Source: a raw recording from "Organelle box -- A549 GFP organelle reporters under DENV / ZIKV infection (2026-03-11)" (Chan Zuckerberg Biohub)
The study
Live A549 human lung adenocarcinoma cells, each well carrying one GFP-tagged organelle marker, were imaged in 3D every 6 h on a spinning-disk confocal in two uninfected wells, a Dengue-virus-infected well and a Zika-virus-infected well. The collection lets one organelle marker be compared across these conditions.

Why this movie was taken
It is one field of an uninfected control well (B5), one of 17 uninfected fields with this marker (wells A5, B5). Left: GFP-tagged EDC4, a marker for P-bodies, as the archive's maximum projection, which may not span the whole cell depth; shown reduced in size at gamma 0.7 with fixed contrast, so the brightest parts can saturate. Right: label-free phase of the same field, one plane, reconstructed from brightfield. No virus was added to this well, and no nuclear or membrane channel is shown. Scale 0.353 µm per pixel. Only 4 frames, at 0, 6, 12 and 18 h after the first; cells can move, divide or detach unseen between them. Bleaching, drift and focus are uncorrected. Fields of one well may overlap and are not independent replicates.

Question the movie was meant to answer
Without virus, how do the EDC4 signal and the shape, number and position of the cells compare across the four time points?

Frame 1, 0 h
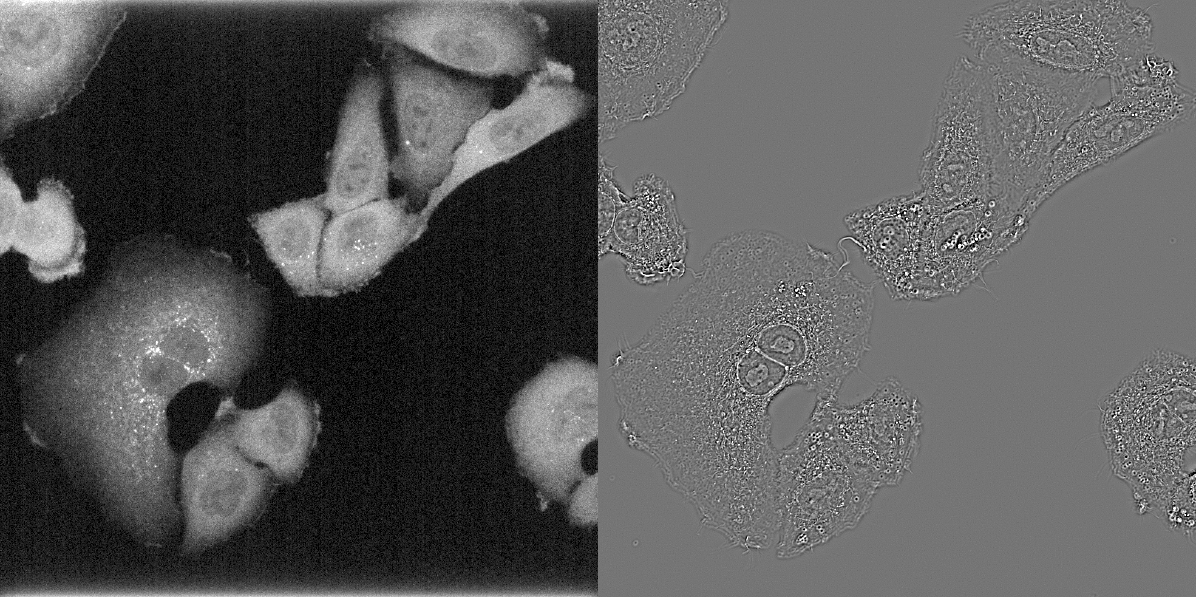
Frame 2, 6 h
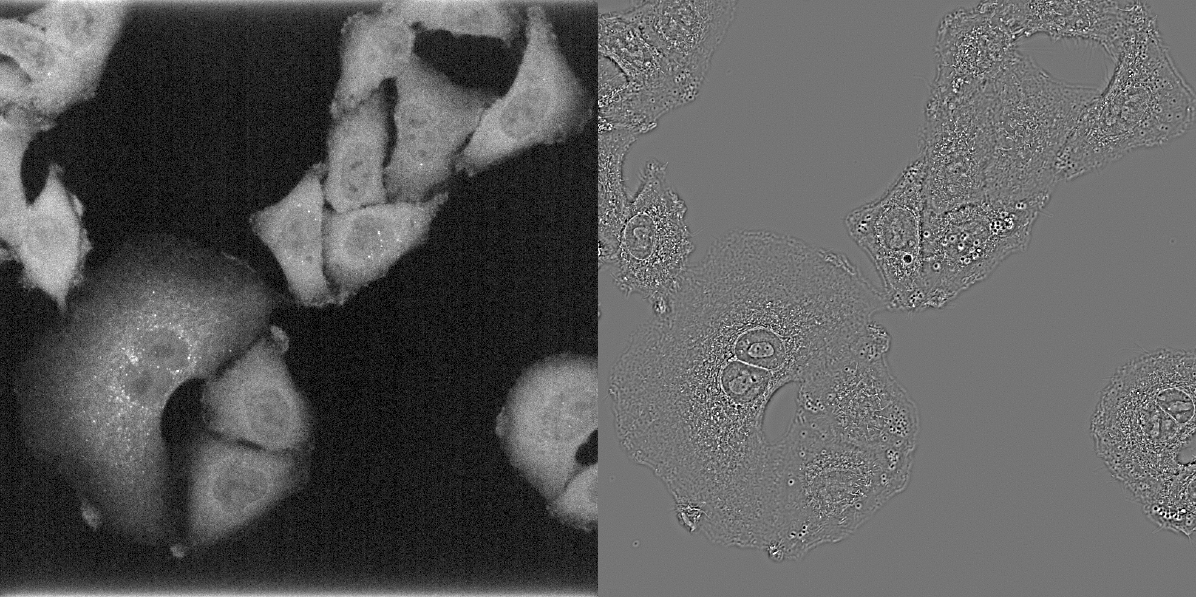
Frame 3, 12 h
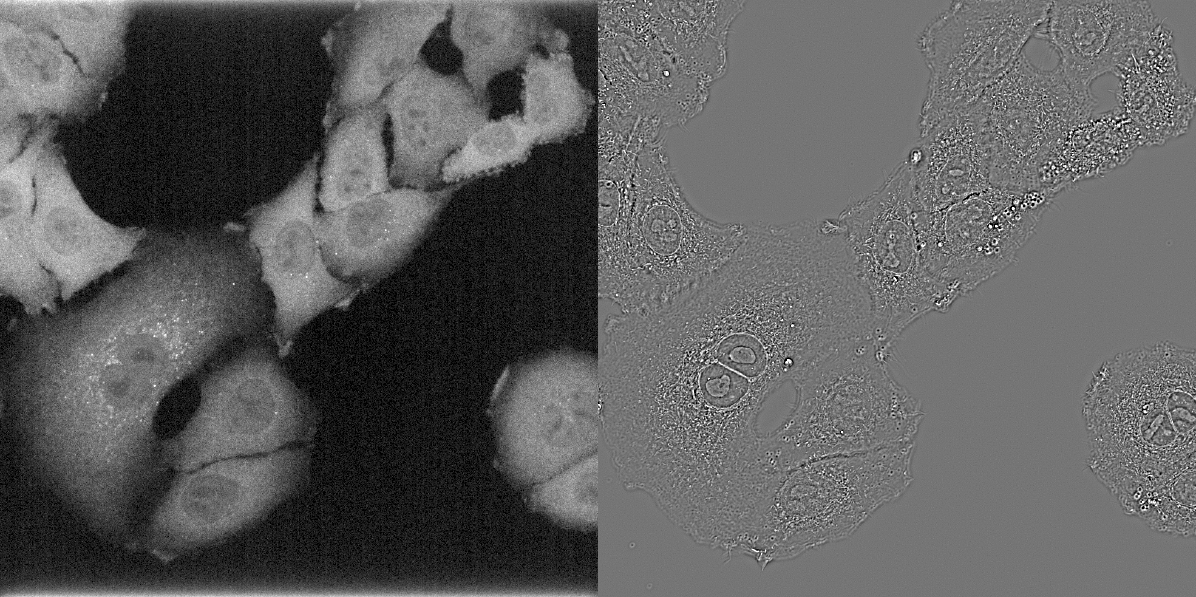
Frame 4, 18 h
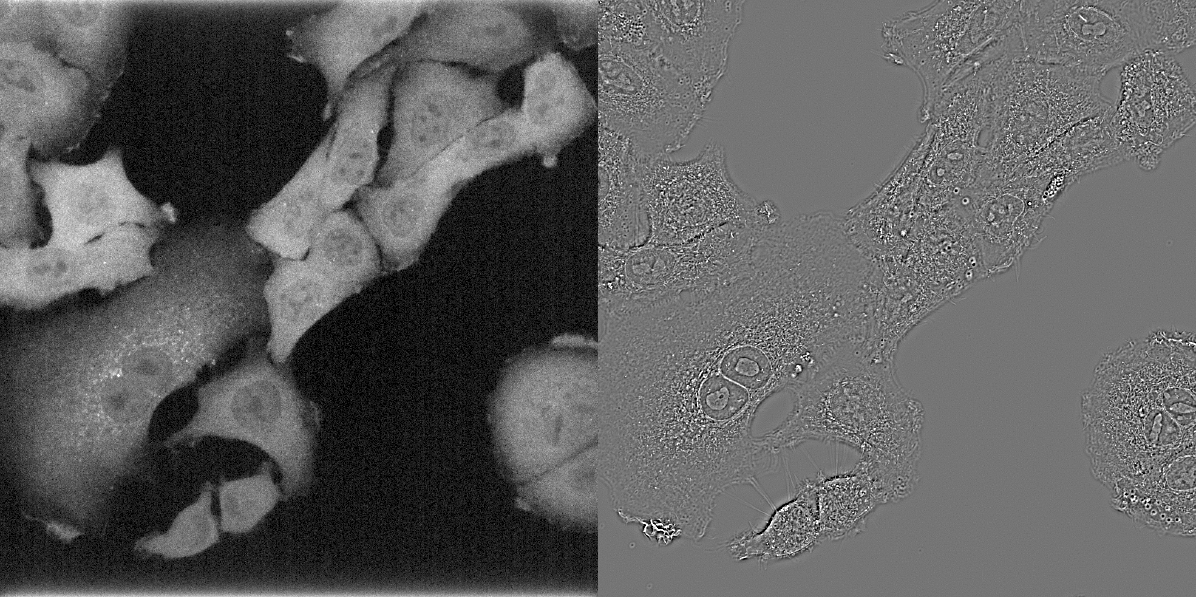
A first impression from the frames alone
EDC4-GFP signal fills the nucleoplasm and spares the nucleoli. Frames: nuclei are only modestly dimmer than cytoplasm and contain darker spots that look like nucleoli. Cytoplasm lying above or below a nucleus could explain signal over it, but would not readily explain spots darker than the rest of the nucleus. Knowledge: EDC4 is a large, mainly cytoplasmic protein whose GFP fusion is too big to enter nuclei passively. Inference: there may be a genuine nuclear EDC4 pool, free GFP or a small fragment cut from the fusion, or general autofluorescence. If it is free GFP or autofluorescence, much of what is read as soluble EDC4 may not be EDC4, which affects every comparison with infected wells.

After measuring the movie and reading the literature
Diffuse EDC4-channel glow fills nuclei, skips nucleoli
In these lung cancer cells the green signal meant to mark cytoplasmic RNA granules also glows over the nucleus and dims over 43 of the 45 nucleoli measured, but the movies cannot say whether that glow is the tagged protein, loose GFP or the cells' own fluorescence.

What the glow is made of could not be tested: there are no single planes, untagged cells, blot or endogenous stain. What can be settled is whether it is there and whether projection alone explains it.

EDC4 is a P-body scaffold, so its GFP fusion would be expected as cytoplasmic dots over haze, with darker nuclei. Instead, nuclei in the main uninfected field are only a little dimmer than cytoplasm and hold darker patches that match the phase-dense nucleoli. After linearising and subtracting background, nuclear signal was 0.75-0.98 of adjacent cytoplasm in 15 outlines and 0.72-0.94 in 20 more. Nucleoli were dimmer than their immediate surround in 28 of 30 (mean 0.84), and in 15 of 15 outlined from phase-only crops (mean 0.79). The two exceptions read 1.03 and 1.10. The dip lies within about one pixel of true register and vanishes for displaced masks. A cruder rotation test was met in only 8 of 15 nuclei. All four other movies, including Dengue and Zika wells, show the same pattern, so infection is not required.

Could the maximum projection make this? Signal in the giant falls five-fold from near the nuclei to the edge, so brightness tracks thickness and ratios are not concentrations. In a simple optical model, empty nuclei reproduced both the bright nucleus and the local dip in 1 of 72 settings, and only with a nucleolus at the exact centre; filled nuclei with half-filled nucleoli did so in 42 of 72. The model is idealised, and it made me drop two weaker arguments: the non-local ratio and a numerical floor. I infer, at about 90%, that soluble fluorescent material really is in the nucleoplasm of these cells. The first reader was right to that point.

The source stays open. Inert GFP also shows a step at nucleoli. Autofluorescence is live in a 'weak' marker set, although a larger fall of diffuse signal in the Zika movie speaks mildly against it as the only source. A true nuclear EDC4 pool is plausible: EDC4 was found in nuclear and chromatin fractions, and GFP-EDC4 was imaged in a nucleus of undamaged U2OS cells, which undercuts the premise that size keeps the fusion out. NLS-EDC4, however, mostly forms nuclear dots.

What remains new is small: counted nucleolar sparing in A549. The practical point is that haze in this channel should not be read as EDC4 amount until untagged cells are imaged. The record says nothing on this.

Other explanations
1) Intact nuclear EDC4 fusion, about 25%. For: fractionation and GFP-EDC4 imaging place EDC4 in nuclei. Against: nothing here links the glow to full-length protein; NLS-forced EDC4 mostly makes nuclear dots, none evident here by eye. Needs: GFP blot, endogenous stain; not runnable.
2) Free GFP or a fragment, about 30%. For: diffuse; inert GFP shows a concentration step at the nucleolus. Against: ratios below 1, though thickness and projection confound them. Needs: GFP blot; not runnable.
3) Autofluorescence as main source, about 35%. For: weak marker, no untagged control; nucleus-versus-cytoplasm fit has intercept 0.12, slope 0.56, r 0.75, equally explained by blur or regression dilution. Against: expected darker nuclei; ZIKV decline. Needs: untagged cells; not runnable.
4) Out-of-focus cytoplasm over essentially empty nuclei, about 10%. For: giant signal falls 0.37 -> 0.07 from perinuclear to edge, so brightness follows thickness; empty curved nuclei gave non-local nucleolus/nucleoplasm values of 0.58-0.89 in the first model; one setting of the second model matches. Against: that match needs a central nucleolus, while many measured nucleoli are off-centre; 71 of 72 settings fail. Nucleolar refraction as a cause of dips was not tested.
5) Display artefact, under 1%: dips survive linearisation and background subtraction.

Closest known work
Nearest: PMC5840268 (opened by passage): HeLa fractionation shows EDC4 in nucleus and chromatin; a confocal image shows 'an example of' a U2OS cell with nuclear GFP-EDC4 without damage; GFP-EDC4 goes to laser-made breaks. Same: GFP-EDC4 signal in nuclei of undamaged human cancer cells. Differs: other cell lines, shown by example; passages read do not mention nucleolar sparing and I did not see the figure. Left as new: only the counted nucleolar sparing and its presence in the measured A549 nuclei, source unknown.
PMC9987799 (opened by passage): NLS-EDC4 mostly forms nuclear dots; EDC4 is usually in cytoplasmic dots; differs from a diffuse glow. With NBDY, NLS-EDC4 was diffuse in 59% of cells, so diffuse nuclear EDC4 is possible.
PMC6053083 (opened by passage): inert GFP in HeLa nuclei has a concentration step at the nucleolus; same kind of pattern for a non-specific probe.
PMC13586276 (opened by passage): GFP alone diffuse in the nucleus, with some granules.
PMC6679011 (opened by passage): nucleoli as dense bodies probed with five-fold GFP; background.

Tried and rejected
Rotated nucleolar masks as a null: only 8/15 nuclei at frac <=0.01, weak for central nucleoli; replaced by the shift test. Non-local nucleolus/nucleoplasm ratio: an empty ellipsoidal nucleus can give 0.58-0.89, so dropped as evidence in favour of local contrast. A '16% floor' for nuclear signal: withdrawn, projection is not additive. Nuclear-versus-cytoplasmic regression as an autofluorescence estimate: intercept not specific. Granule counting: no usable noise control. Searches for A549 autofluorescence and for EDC4 in DENV/ZIKV: nothing decisive.

